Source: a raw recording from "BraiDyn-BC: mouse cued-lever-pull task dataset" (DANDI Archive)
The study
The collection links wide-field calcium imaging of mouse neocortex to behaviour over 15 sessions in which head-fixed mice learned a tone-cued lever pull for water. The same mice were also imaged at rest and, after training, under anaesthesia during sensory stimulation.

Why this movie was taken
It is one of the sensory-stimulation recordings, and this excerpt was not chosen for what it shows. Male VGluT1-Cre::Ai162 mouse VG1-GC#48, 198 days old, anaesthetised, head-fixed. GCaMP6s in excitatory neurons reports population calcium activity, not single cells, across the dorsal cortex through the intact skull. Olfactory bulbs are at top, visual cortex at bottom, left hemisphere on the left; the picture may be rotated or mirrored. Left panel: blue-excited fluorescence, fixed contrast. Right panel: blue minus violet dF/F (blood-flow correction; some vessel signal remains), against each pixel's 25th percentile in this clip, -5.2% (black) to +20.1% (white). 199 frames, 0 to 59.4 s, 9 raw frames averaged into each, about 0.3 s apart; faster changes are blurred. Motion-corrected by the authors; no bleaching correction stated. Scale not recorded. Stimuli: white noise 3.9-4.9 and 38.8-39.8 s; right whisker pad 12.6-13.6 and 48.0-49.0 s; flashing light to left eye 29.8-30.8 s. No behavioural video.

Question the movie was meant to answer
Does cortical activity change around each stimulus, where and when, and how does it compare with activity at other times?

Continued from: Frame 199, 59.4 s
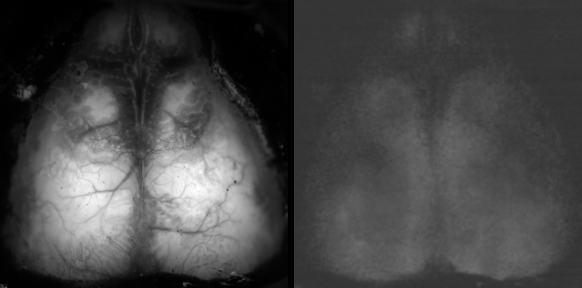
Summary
The anaesthetised cortex alternates between up states, when excitatory populations fire and GCaMP6s brightens, and down states, when both hemispheres fall largely silent together. Recurrent excitation probably sustains each event until adaptation, synaptic depression or inhibition ends it; callosal axons or shared thalamic drive could keep the hemispheres similar. These cycles ran from 0.0 to 59.4 s, with peaks usually every two to four seconds, with and without stimuli.

Their order varied. Activity began in medial mid-length cortex at 2.1 and 11.1 s, spread from front to back at 8.1, 26.4, 28.8, 38.1, 40.2, 43.8 and 55.5 s, and appeared almost everywhere at once at 46.8 and 58.2 s. Paired visual foci often faded last (3.9, 42.9, 45.9 s), but frontal cortex brightened late at 10.5 and 31.2 s. Deep troughs came at 7.8, 25.8, 33.6, 37.2, 51.3 and 54.9 s, perhaps exaggerated by blood volume. The olfactory bulbs brightened from 13.5 s, stayed high until about 22 s and returned to baseline by about 33 s, largely independently of the neocortex.

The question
Partly. Activity changes around every stimulus, but spontaneous events are as large or larger, so size and timing alone prove little; location says more. Right whisker stimulation gives good evidence: a left lateral focus, probably barrel cortex, emerged at one site within 0.3-0.6 s of both onsets (12.9 and 48.3 s), exceeded the right by 6-8% dF/F and outlasted the collapsing cortex. No unstimulated left bias at that site was as large; the lateral focus at 44.1 s was weaker and more anterior. Both stimuli were also followed by a rebound 1.2 s after the previous peak, the shortest intervals in the clip. After left-eye light, right visual cortex brightened at 31.2-31.8 s, twice as right-biased as at any other time, and a right bias at that site also followed left-eye light in another session of this mouse. It came after light offset, and a left visual focus of similar asymmetry arose unlit at 39.0 s, so it is only probable. Neither noise produced a clear auditory focus, and the lateral edge is poorly viewed. In other mice, sensory responses during slow waves vary with the refractory period after the last wave (PMC9722264), so repeated trials sorted by cortical state are needed.

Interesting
1. Up states start in different places: medial (11.1 s), frontolateral (40.2 s) or almost everywhere (58.2 s). Waves in both directions are known under anaesthesia (PMC5401891). Ignition may follow whichever circuit recovers first, but the same parietal zones led at 11.1 s and lagged at 46.8 s. The variation is clear, the cause uncertain. Faster imaging with thalamic recording, or local optogenetic ignition at set delays after silence, could test it.

2. The bulbs brightened about 0.9 s after the first whisker stimulus began and stayed bright while the neocortex cycled repeatedly. Sustained odour or breathing drive could explain this; the rise is similar before blood-flow correction, so blood volume is an unlikely main cause. The decoupling is fairly sure; the stimulus link is open, because the second trial gave no clear response, although smaller rises followed whisker stimuli in another session of this mouse. Respiration recording, nasal occlusion and sham stimuli would help.

3. Paired visual foci often outlast their neighbours without light. Visual circuits may have longer up states, or larger calcium loads may simply clear later. The pattern is moderately sure, the mechanism unknown. Electrodes in visual and frontal cortex could compare when spiking stops.

